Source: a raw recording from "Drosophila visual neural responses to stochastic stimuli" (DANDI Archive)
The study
The authors image neurons of the motion-detection circuit in the optic lobe of living fruit flies by two-photon microscopy during visual stimulation. They alter ion channel expression in single cell types to ask how the timing of excitatory and inhibitory inputs relates to the speed tuning of the direction-selective T4 (light edges) and T5 (dark edges) cells. Mi1 is one of the excitatory inputs to T4.

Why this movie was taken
It is one of many recordings, here from a female fly that is, going by its label (T4T5_GC6f_Mi1), a genetic control with the Mi1 driver and no manipulation. T4 and T5 express GCaMP6f, brighter when calcium rises. Left: fluorescence, fixed contrast. Right: dF/F against each pixel's 25th percentile in this clip, -43.6% (black) to +427% (white). The clip covers 0 to 59.69 s, the first 780 of 11199 raw frames, 4 averaged per frame (about 0.31 s, assuming 13 Hz; the series header says 3 Hz). Slight smoothing; frames appear already motion-corrected, so black margins or jumps may be artefacts, and horizontal stripes or uniform flicker are probably stray stimulus light. Bleaching is uncorrected. What was shown and when is not stored; scale and orientation are unknown, and no structures are labelled.

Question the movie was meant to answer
When and where does calcium change in T4 and T5 cells of a control fly during a visual stimulus session?

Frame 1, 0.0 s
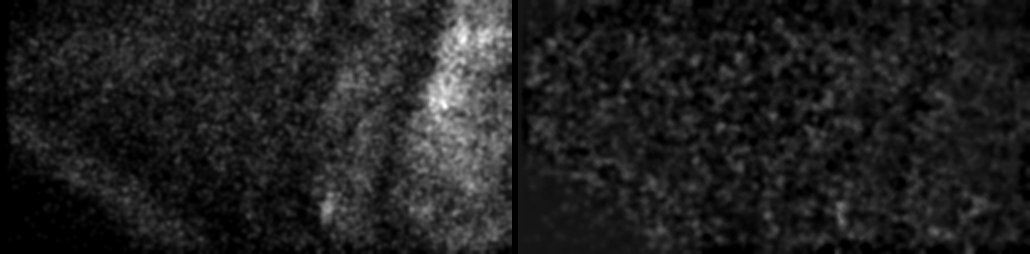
T4 and T5 cells are the first direction-selective neurons of the fly's motion pathway. Known anatomy puts T4 dendrites in the innermost medulla layer and T5 dendrites in the first lobula layer; both send axons to the lobula plate, where four subtypes sort into four layers by preferred direction, and their cell bodies mix in the cellular rind of the lobula plate [PMC4496578]. Each T4 dendrite compares excitation, partly from Mi1, with inhibition from neighbouring points in visual space, so that a light edge moving the right way depolarises the cell and opens voltage-gated calcium channels. T5 does the equivalent for dark edges. GCaMP6f reports the calcium, lagging and smoothing the voltage. This control fly, with the Mi1 driver but no manipulation, gives the normal responses against which altered channel expression can be judged.

At the start the cells appear close to rest. GCaMP6f is brightest in a dense, lumpy band along one side of the field, which could be packed cell bodies or a layer of processes. A fainter strand parallel to it and a dim oblique band far across are probably layers of T4/T5 processes, but I cannot say which. Resting brightness reflects how much indicator and membrane is packed there as well as calcium. The dF/F map shows only fine speckle, in the close-up too, with no layer or terminal group raised together, so no coordinated response is evident yet.

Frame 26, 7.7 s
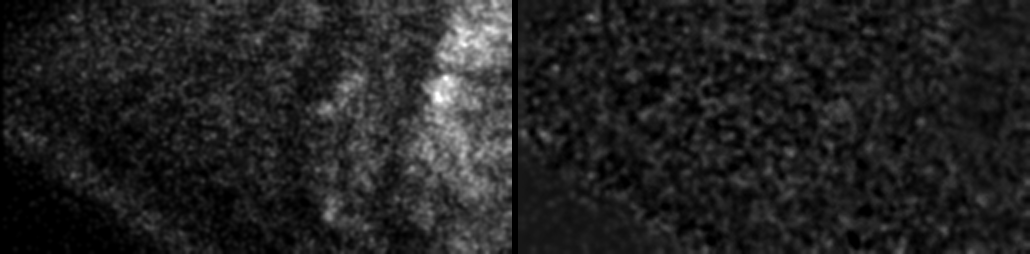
T4 and T5 cells show one brief, widespread rise in calcium signal as the recording starts, then stay near baseline until about 8 s. Between 0.3 and 0.6 s GCaMP6f brightens by roughly half across the strand, the dim zone and the fine fibres beyond it, and it is nearly back to rest by 1.5 s. The space outside the tissue barely brightens, so this is more than stray light. It could be the cells answering the sudden start of scanning light or of the stimulus, or the tail of an earlier response; a settling of the image after the dimmer first frame may add to it.

Afterwards no layer or group of terminals rises and holds above the speckle in dF/F, and isolated bright points do not last, as expected of photon noise rather than GCaMP6f, whose signals decay over hundreds of milliseconds. The brightest clump at the edge of the dense band persists with little dF/F change, so it is probably a spot rich in indicator rather than a response.

In other recordings, T4 and T5 respond weakly to static or uniform scenes and strongly to edges moving in their preferred direction. This quiet would fit a blank or static screen, and the unchanging darkness outside the tissue gives no sign of a change in screen brightness.

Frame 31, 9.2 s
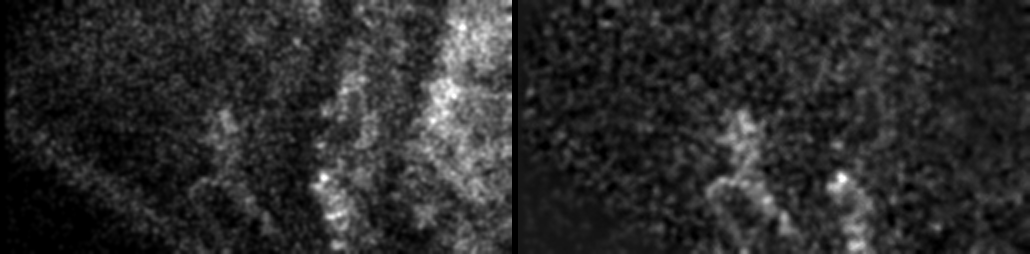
A subset of T4/T5 cells now raises calcium together, the first localised response of the clip. GCaMP6f starts to brighten at about 8.3 s where the fainter strand meets the field edge and in the dim zone between that strand and the oblique band. By 9.2 s the signal has strengthened and spread along both, filling a clump in the strand and a branching set of processes, almost invisible at rest, around a dark gap. This persistence and shared shape rule out noise.

The climb takes about a second, slower than GCaMP6f's own rise, so calcium is probably still entering while neighbouring cells are recruited. Because the optic lobe maps visual space point by point, a spread along two separate sites at once would fit an edge sweeping across receptive fields, though the stimulus is unknown. Most of the dense band hardly changes, but one round spot on the margin facing the strand rises by more than a third at 9.2 s. It is probably the cell body of a responding cell, where calcium changes less than in fine processes.

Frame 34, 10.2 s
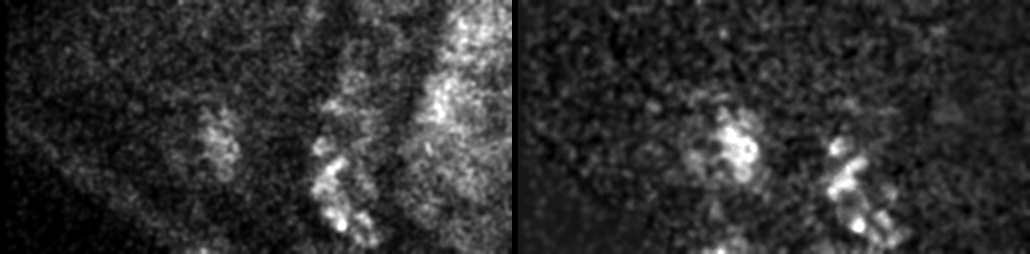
The active T4/T5 cells keep raising calcium, but which processes carry it changes. In the dim zone, GCaMP6f signal builds step by step into a compact clump, while the fine branches around the dark gap fade from about 9.5 s and are nearly gone by 10.2 s. Along the strand, the response strengthens at the sites near the field edge, and a separate spot lights up on their dense-band side. The end of the oblique band at the field edge also more than doubles its signal, so a third layer is taking part.

Fading within about half a second fits calcium entry stopping in those branches, followed by clearance and indicator decay, while neighbours are still being driven. That could reflect local stimulus features passing from one set of receptive fields to the next. The empty space outside the tissue starts to brighten slowly at about 9.5 s; it holds no indicator, so this is probably stray light from a screen that is growing brighter. In other work T4 answers brightness increments [PMC5582866], so a light edge driving T4 would fit, although the stimulus is not recorded.

The round spot on the dense band's margin is now about 60% above rest, again as a responding cell body would be.

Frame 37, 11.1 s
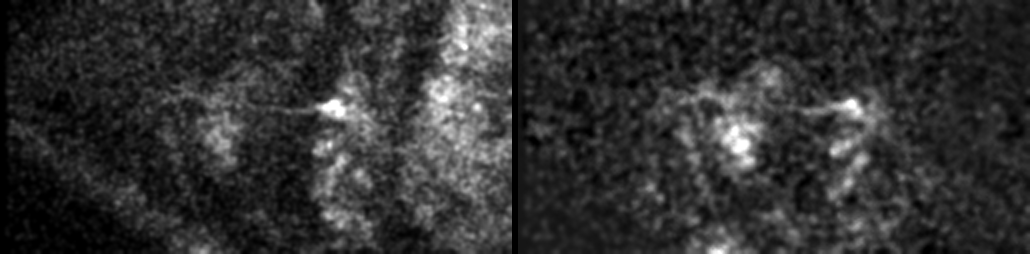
T4/T5 activity is moving along the strand as one group of processes falls toward baseline and a neighbouring one takes over. The clump near the field edge loses almost half its rise between 10.2 and 10.5 s, while a spot farther along, climbing since about 9.8 s, becomes the strand's strongest signal by 10.8 to 11.1 s. The dim-zone clump stays active but weakens somewhat, with fainter signal joining beside it on the same side as the new spot. In the oblique band the site at the field edge is now at its highest, about three times its resting brightness. Parallel shifts in strand and dim zone, all away from the field edge, fit retinotopic drive sweeping across neighbouring receptive fields, while stray light outside the tissue keeps rising.

By 11.1 s a thin neurite runs from the new spot toward the dim zone. It is probably part of one strongly driven cell, though its far end cannot be traced. If such neurites join the sites, they may be compartments of the same cells as well as neighbours recruited in turn. The round spot on the dense band's margin is already sinking, so its cell was probably driven early in the sweep.

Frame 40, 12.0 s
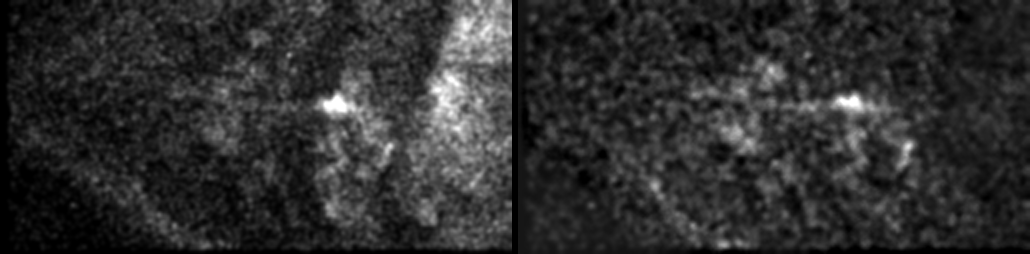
The T4/T5 response is narrowing to one strongly driven site while the rest winds down. Calcium in the new strand spot is highest at 11.4 to 11.7 s and only slightly lower by 12.0 s. The dim-zone clump loses about half its signal by 11.4 s and two thirds by 11.7 s, and the spot beside it, farther from the field edge, peaks near 11.7 s and is fading by 12.0 s. In the oblique band the strongest signal likewise moves inward from the edge, reaching mid-band at 11.4 to 11.7 s. This staggered order suggests drive passing on through all three layers, with GCaMP6f decay prolonging each tail.

The thin neurite persists in every frame and at 11.7 s can be followed into the dim zone, where it appears to meet a faint branch. This strengthens the idea that the two sites include compartments of the same cells, although overlapping neurites could look alike. A short process between strand and dense band rises from about 11.1 s, peaks at 11.7 s and is still bright at 12.0 s, so it joins later than the strand spot. A second round spot in the dense band rises by about 40% at 11.7 s, probably another cell body.

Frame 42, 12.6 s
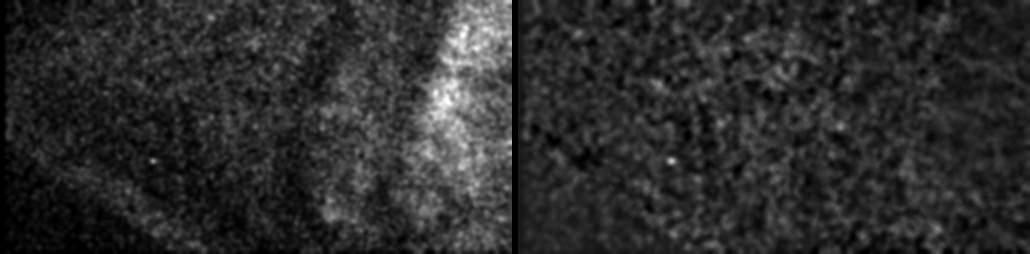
The T4/T5 response ends, and most active cells return to near their calcium baseline about four seconds after they first brightened. The strand spot loses nearly half of its GCaMP6f rise between 12.0 and 12.3 s and almost all the rest by 12.6 s. The thin neurite outlasts its surroundings as a faint line at 12.3 s, and by 12.6 s it has sunk into the speckle together with the last dim-zone signal. The short process near the dense band falls over the same half second, having been active for about a second.

Unlike the earlier staggered fading, these sites drop almost together. Stray light outside the tissue is still rising, so the screen has probably not gone dark; more likely the moving feature has left these cells' receptive fields or motion has stopped, with calcium channels closing and pumps and exchangers clearing the residue. The oblique band's signal falls back too. A round spot on the dense band's margin is still about a third above rest, which would fit a cell body clearing calcium more slowly than thin processes.

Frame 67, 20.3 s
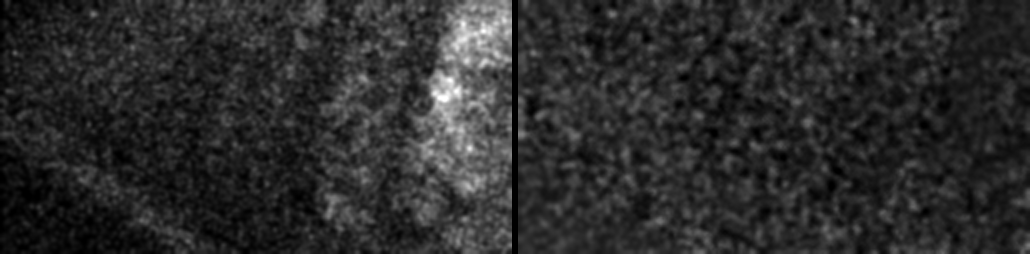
T4 and T5 cells stay close to their calcium baseline for nearly eight seconds after the response, without a visible rebound. The strand and dim zone that were active at 9 to 12 s show only speckle in dF/F, and faint thin shapes, such as one at 15.1 s, do not last into the next sampled moment. The round spot on the dense band's margin is the last to settle, at about 14 s. Calcium entry has therefore probably stopped and the earlier load has been cleared, leaving these cells able to respond again.

The whole field, including empty space outside the tissue, is nevertheless brighter than at the start, levelling off at about 13.5 s and holding to 20 s. This uniform offset is probably stray light from a screen that stays lit; once it is allowed for, no layer remains raised. The slight overall lift in dF/F, including the oblique band, is therefore not calcium. Silence under steady light is what is expected of motion detectors, which respond to moving edges rather than to brightness itself.

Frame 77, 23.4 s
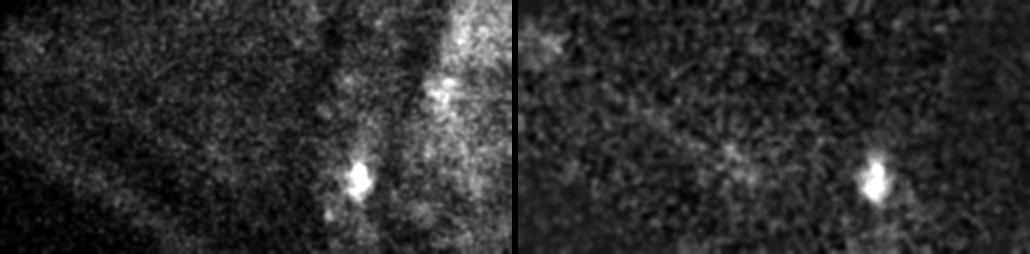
T4/T5 cells begin a second coordinated response, and this one concentrates in a single compact site on the strand. Calcium there is near baseline at 22.2 s and raised as a faint elongated clump at 22.5 s. It is strong by 22.8 s and has brightened and broadened by 23.4 s, when its core reaches the top of the dF/F scale and any further rise there would be hidden. The climb again takes about a second, so calcium entry probably continues beyond the first opening of the channels. The brightest part shifts slightly away from the field edge, which could mean neighbouring terminals or branches are joining in.

Stray light outside the tissue has been falling since about 21 s, so the screen is probably darkening. In other work T5 answers brightness decrements [PMC5582866], so these may be mainly T5 cells. The site lies nearer the dense band than the clump active at 9 to 10 s, as terminals in another layer might.

The dim zone follows weakly: a patch appears at 22.8 s, and by 23.4 s a faint oblique streak extends from it, probably neurites, while another patch brightens at the far corner, which was silent in the first response. The oblique band and the round spots in the dense band do not rise.

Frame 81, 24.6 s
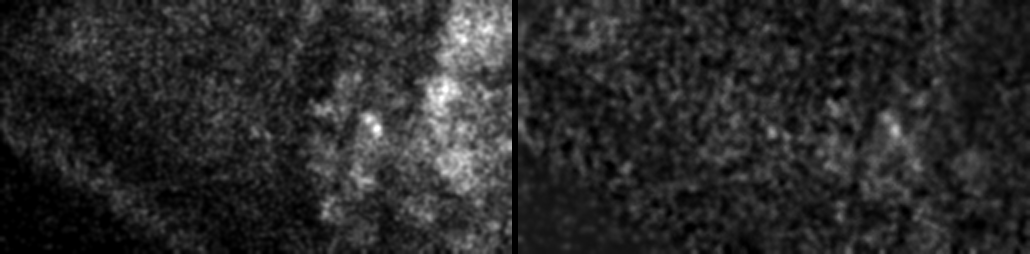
The second T4/T5 response moves on from its first strand site, which empties much faster than it filled. Calcium there stays high to 24.0 s, drops by about half by 24.3 s and is near baseline by 24.9 s. As the core breaks up at 24.0 s, fine GCaMP6f-filled processes appear around it, looping toward the dense band, and a spot farther from the field edge takes over, rising from 23.7 s, peaking at 24.3 s and fading at 24.6 s. As in the handover at 11 s, drive probably passes to neighbouring receptive fields.

The dim-zone patch fades from 24.3 s, while the far-corner patch holds its signal to 24.6 s. Stray light outside the tissue drops to nearly its dark level between 24.0 and 24.6 s, so the change at these sites comes as the screen probably darkens fastest. An edge of darkness crossing the receptive fields would fit both the order and the T5 reading. The image shifts slightly at 24.6 s, which may alter how the fine processes look, but the main drop comes before it.

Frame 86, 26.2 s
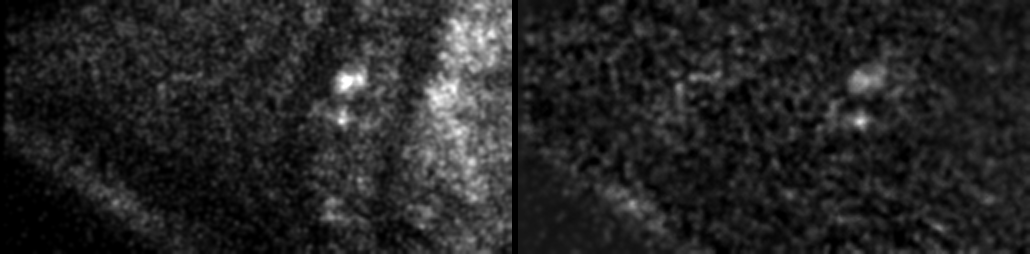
Calcium now rises in the next set of T4/T5 processes along the strand, less than a second after the previous site had faded into the speckle by 24.9 s. A faint patch at 25.2 s becomes, by 25.5 s, a bright arc with a spot beside it, while a thin curved neurite lights up in the dim zone. The arc and spot look like parts of a loop at 25.8 s, and two compact spots dominate at 26.2 s. All lie farther from the field edge than the spot of 24.3 s, so this is probably a continuation of the same travelling activation rather than a separate event.

Stray light is still settling toward its dark level, so one darkening sweep could drive different cells in turn, the gap being receptive fields or cells that this plane does not sample. The dimming of the neurite at 26.2 s may be partial loss of focus as well as calcium clearance.

The oblique band also rises in dF/F from 25.5 s, but the whole image shifts slightly across it at the same moment and the empty space beside it rises too, so movement is the likelier cause. The dense band shows no clear rise.

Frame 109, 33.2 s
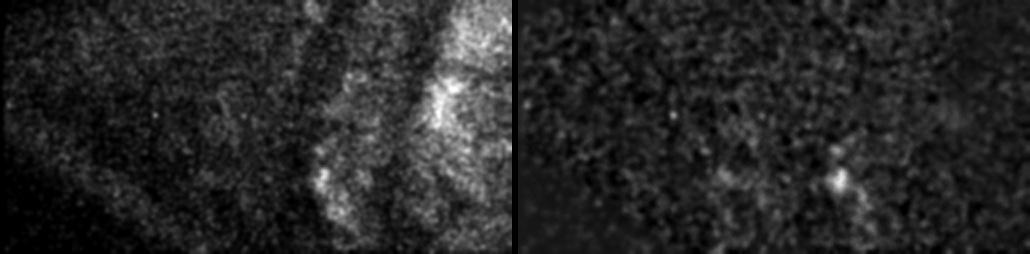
T4/T5 cells finish this activity, rest for several seconds, then respond again at a different place. The larger strand spot peaks at 26.5 to 26.8 s, when the curved dim-zone neurite shows again, so calcium was still entering. Both then weaken, and the spots are nearly lost by 28.0 s. No site stands out from 29.5 to 32.0 s, while the space outside the tissue is dark.

The next response is faint at 32.3 s. At 32.9 s a thin neurite already joins a dim-zone site to the strand, and by 33.2 s calcium is high in a strand clump back near the field edge, with a smaller spot on one side and a faint tail on the other. A neurite active from the start suggests strand and dim zone include compartments of the same cells. On the dense band's margin, the round spot of the first response is again about 50% above rest, so the same cell has probably been driven twice.

This onset comes 24 s after that of the first response, and stray light again begins to rise, so a stimulus cycle with a brightening half and a darkening half is likely. The oblique band's dF/F had outlasted the spots, fading by about 29 s as the image shift settled.

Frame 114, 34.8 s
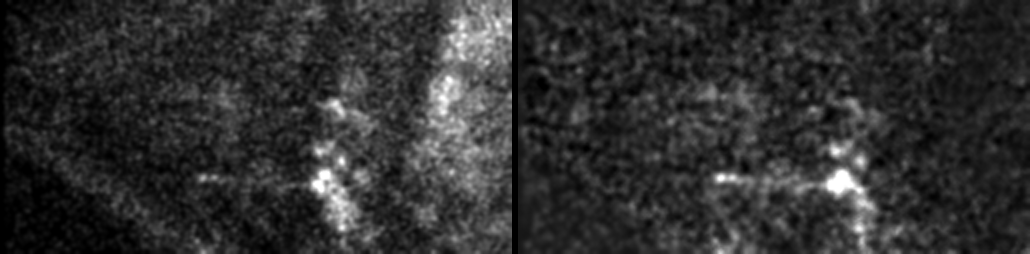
The present T4/T5 response wavers, then surges as a single connected structure. After 33.2 s the main strand clump weakens, reaching its low near 34.2 s, while calcium rises in the smaller spot beside it and at a site still farther along, so neighbouring processes are being recruited as the first site slackens. All are raised at 34.5 s; by 34.8 s the clump has jumped to the top of the dF/F scale, with its tail brighter too. Renewed drive to the same cells, or to neighbours sharing the site, would fit, since decaying indicator could not brighten again. Stray light outside the tissue rises fastest between 33.5 and 34.2 s, just before the surge.

A thin neurite now runs almost unbroken from the clump to a dim-zone spot, along the path faintly seen at 32.9 s. This is the clearest evidence yet that the two sites include compartments of the same cell, perhaps joined by an axon, although overlapping neurites remain possible.

The round spot on the dense band's margin peaks about 60% above rest at 33.5 to 33.8 s and has almost returned by 34.8 s. The band's dimming is therefore probably one cell body losing calcium, not a change of focus.

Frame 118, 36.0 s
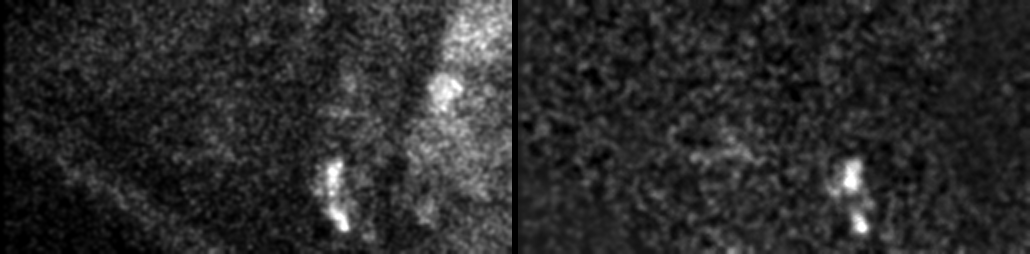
The T4/T5 response retreats from the thin neurite but is sustained on the strand, where it now travels toward the field edge. Calcium signal in the neurite and its dim-zone spot weakens by 35.1 s and is lost by 35.4 s, and the small spots beside the clump fade with it. The clump stays bright through 35.1 s, then weakens to 35.7 s as its shape changes from a compact mass to an angled, then elongated one. A spot toward the dense band comes up at 35.1 to 35.4 s and is gone by 36.0 s.

By 36.0 s the tail on the edge side has become the strongest site, with a second site near the former clump and only a weak dim-zone patch. This is the reverse of the order at 9 to 12 s, when activity moved away from the edge, so a light edge moving the other way would fit: stray light is again rising, but with its steepest part early instead of late. A second round spot in the dense band, the one that rose at 11.7 s, jumps by about 80% at 35.1 s and then fades, probably a cell body whose cell has just been driven.

Thin neurites probably clear calcium faster than swellings, so the loss of the neurite while the clump persists neither confirms nor rules out that they belong to one cell.

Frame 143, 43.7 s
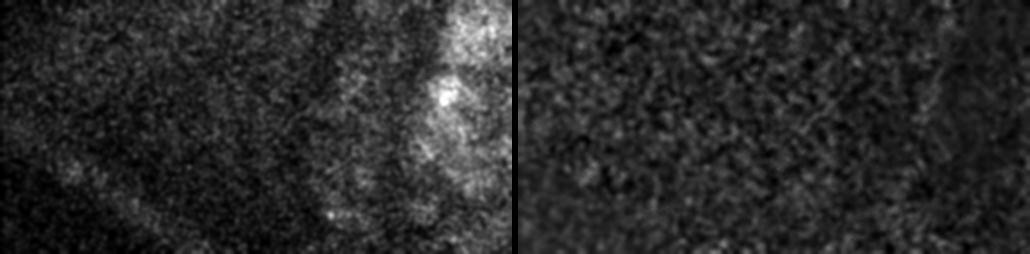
The fourth T4/T5 response ends and the cells return to rest. The strand site near the former clump wanes from 36.0 s, while the one closer to the field edge holds its calcium to 36.9 s; both halve or nearly so by 37.2 s and are close to the speckle by 37.8 s, with a trace of GCaMP6f signal left in the dim zone at 37.2 s. The edge-side site lasting longest fits drive leaving toward the edge, after which calcium is pumped out and the indicator unbinds within about half a second. No further site is seen taking over, perhaps because the active cells now lie outside the field.

From 38.5 to 43.7 s no strand or dim-zone site rises and holds. As at 13 to 20 s, the whole field sits on a uniform offset that is equally present outside the tissue, so the screen is probably lit and static, and these motion-sensitive cells have nothing to answer. The slight patchiness of the oblique band at 43.7 s rides on that offset, and the faint dF/F line edging the dense band is not shared by the strand or dim zone; neither is good evidence of calcium entry.

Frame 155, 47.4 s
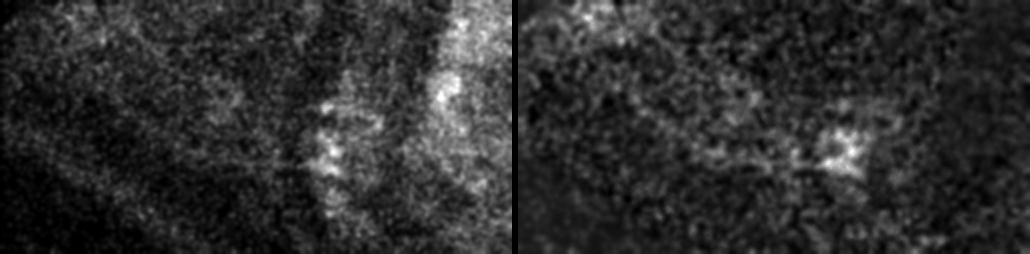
T4/T5 cells stay at rest until about 46.5 s, then launch a fifth response, again as stray light outside the tissue falls, this time from about 45.5 s, some 24 s after the previous fall began. At 46.5 s a strand patch and a haze in the far corner rise together. By 46.8 s a thin, curved neurite is raised in dF/F along much of the dim zone, running from the strand toward the far corner. By 47.4 s calcium fills a larger, ring-like cluster on the strand, probably several neighbouring terminals or branches, while the far-corner patch and a second dim-zone patch also strengthen. The neurite is still visible but now weaker than the cluster.

The far corner has risen in both darkening phases and in neither brightening one. T5 dendrites, which sit in the first lobula layer and answer darkening, would behave this way, so the curved neurite may be a T5 axon running from there to its terminals on the strand. That the two ends rise within one 0.3 s frame, with the thin link visible one frame later, cannot show which was activated first. The dense band shows no clear dF/F rise, and its round spots, active while the light rose, stay at rest.

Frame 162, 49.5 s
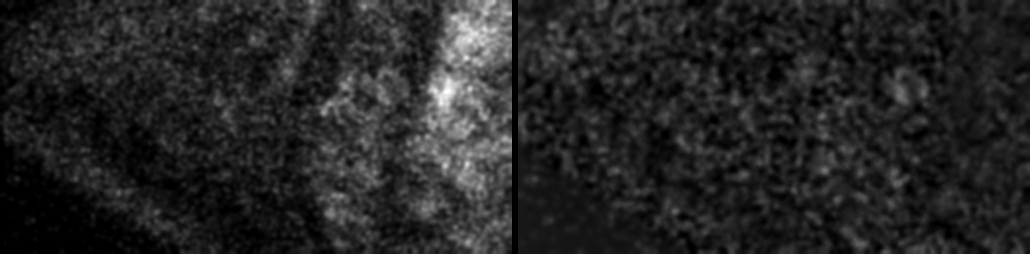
The fifth T4/T5 response peaks across several connected compartments, then returns to baseline within about two seconds. At 47.7 s calcium is highest together in the ring-like strand cluster, the curved neurite and the far-corner patch, and a separate strand spot joins them. By 48.0 s the cluster has broken into bright points and a short process has lit up on its dim-zone side, while the neurite thins and a second fine process runs roughly parallel to it. At 48.6 s the cluster is much weaker, but the separate strand spot brightens a second time and another thin neurite leads from it into the dim zone.

So the link is probably a set of neurites from neighbouring cells rather than a single axon, as expected of retinotopically ordered T4/T5 cells. The cluster and spot linger faintly at 48.9 s and are lost by 49.5 s, just as stray light outside the tissue reaches its dark level. That fits an end of drive when a darkening sweep is complete, followed by calcium clearance. The far corner fades more slowly, as a larger pool of dendrites might. A small ring on the strand's dense-band side is raised from 49.2 to 49.8 s, more likely a last, weak local response than noise.

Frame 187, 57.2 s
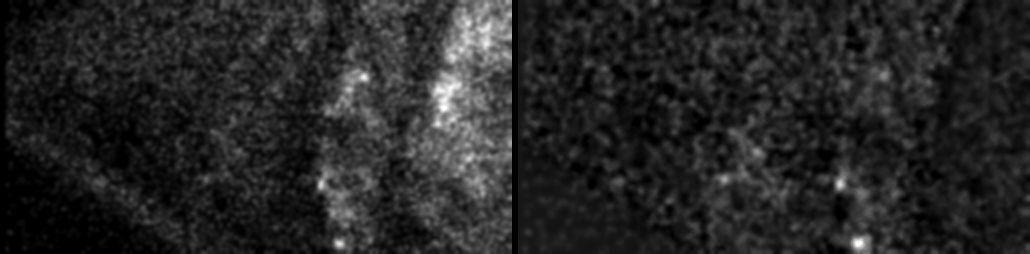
T4/T5 cells rest for about six seconds after the fifth response, then begin a sixth at a few small sites. No strand or dim-zone site rises and holds from 50.8 to 56.0 s, while the space outside the tissue is dark, so the previous calcium load has probably been cleared and nothing new is driving the cells. The first weak rise comes between 56.6 and 56.9 s, and by 57.2 s two compact strand spots stand out in both fluorescence and dF/F, the stronger close to the field edge, while a weak, branching patch rises in the dim zone.

This starts about 48 s after the first response and at the same places, the field-edge end of the strand and the branches of the dim zone. A repeat of the same stimulus after two 24 s cycles would explain it. Strand and dim zone become visible within the same frame, so I cannot tell which rose first; they may be compartments of the same cells or share retinotopic drive. The strand spots may be terminals or swellings where calcium is concentrated, with thinner processes making the fainter patch. A clump elsewhere on the strand also looks brighter, but its dF/F barely rises. The dense band shows no clear rise yet.

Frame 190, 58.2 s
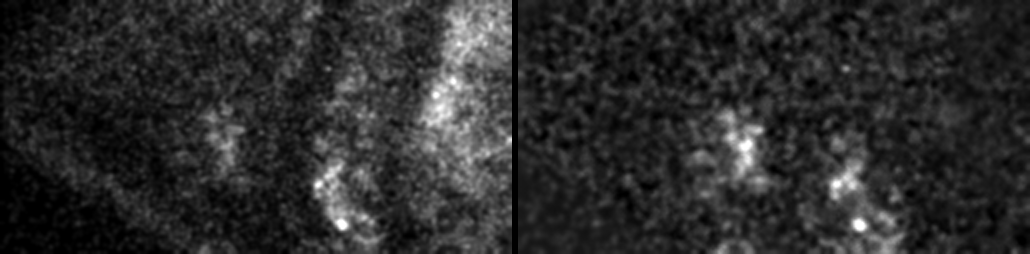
The sixth T4/T5 response builds over about a second, along the strand first and then in a dim-zone clump. Calcium spreads from the two strand spots into a chain between them by 57.5 s, and the clump farther from the field edge peaks at 57.8 s. Dim-zone branches nearest the edge rise with the strand, while the dim-zone clump stays diffuse until 57.8 s and at 58.2 s sharpens into a bright, branching cluster as the strand clump weakens slightly.

Voltage would cross a small neuron within milliseconds, so a lag of about 0.3 s suggests differently timed drive to neighbouring cells, or slower calcium build-up in one compartment, rather than simple conduction. The same order, edge branches first and clump second, was seen at 8.6 to 9.5 s, and stray light again starts to rise, so a repeated light-edge sweep is likely.

The spot at the field edge weakens after 57.5 s and another takes over slightly inward. The strand clump barely moves, so this is probably a handover between terminals. By 58.2 s a faint curved process lies beside the new spot, toward the dense band, where the round spot on the margin is again about 50% above rest, as in both earlier brightening responses.

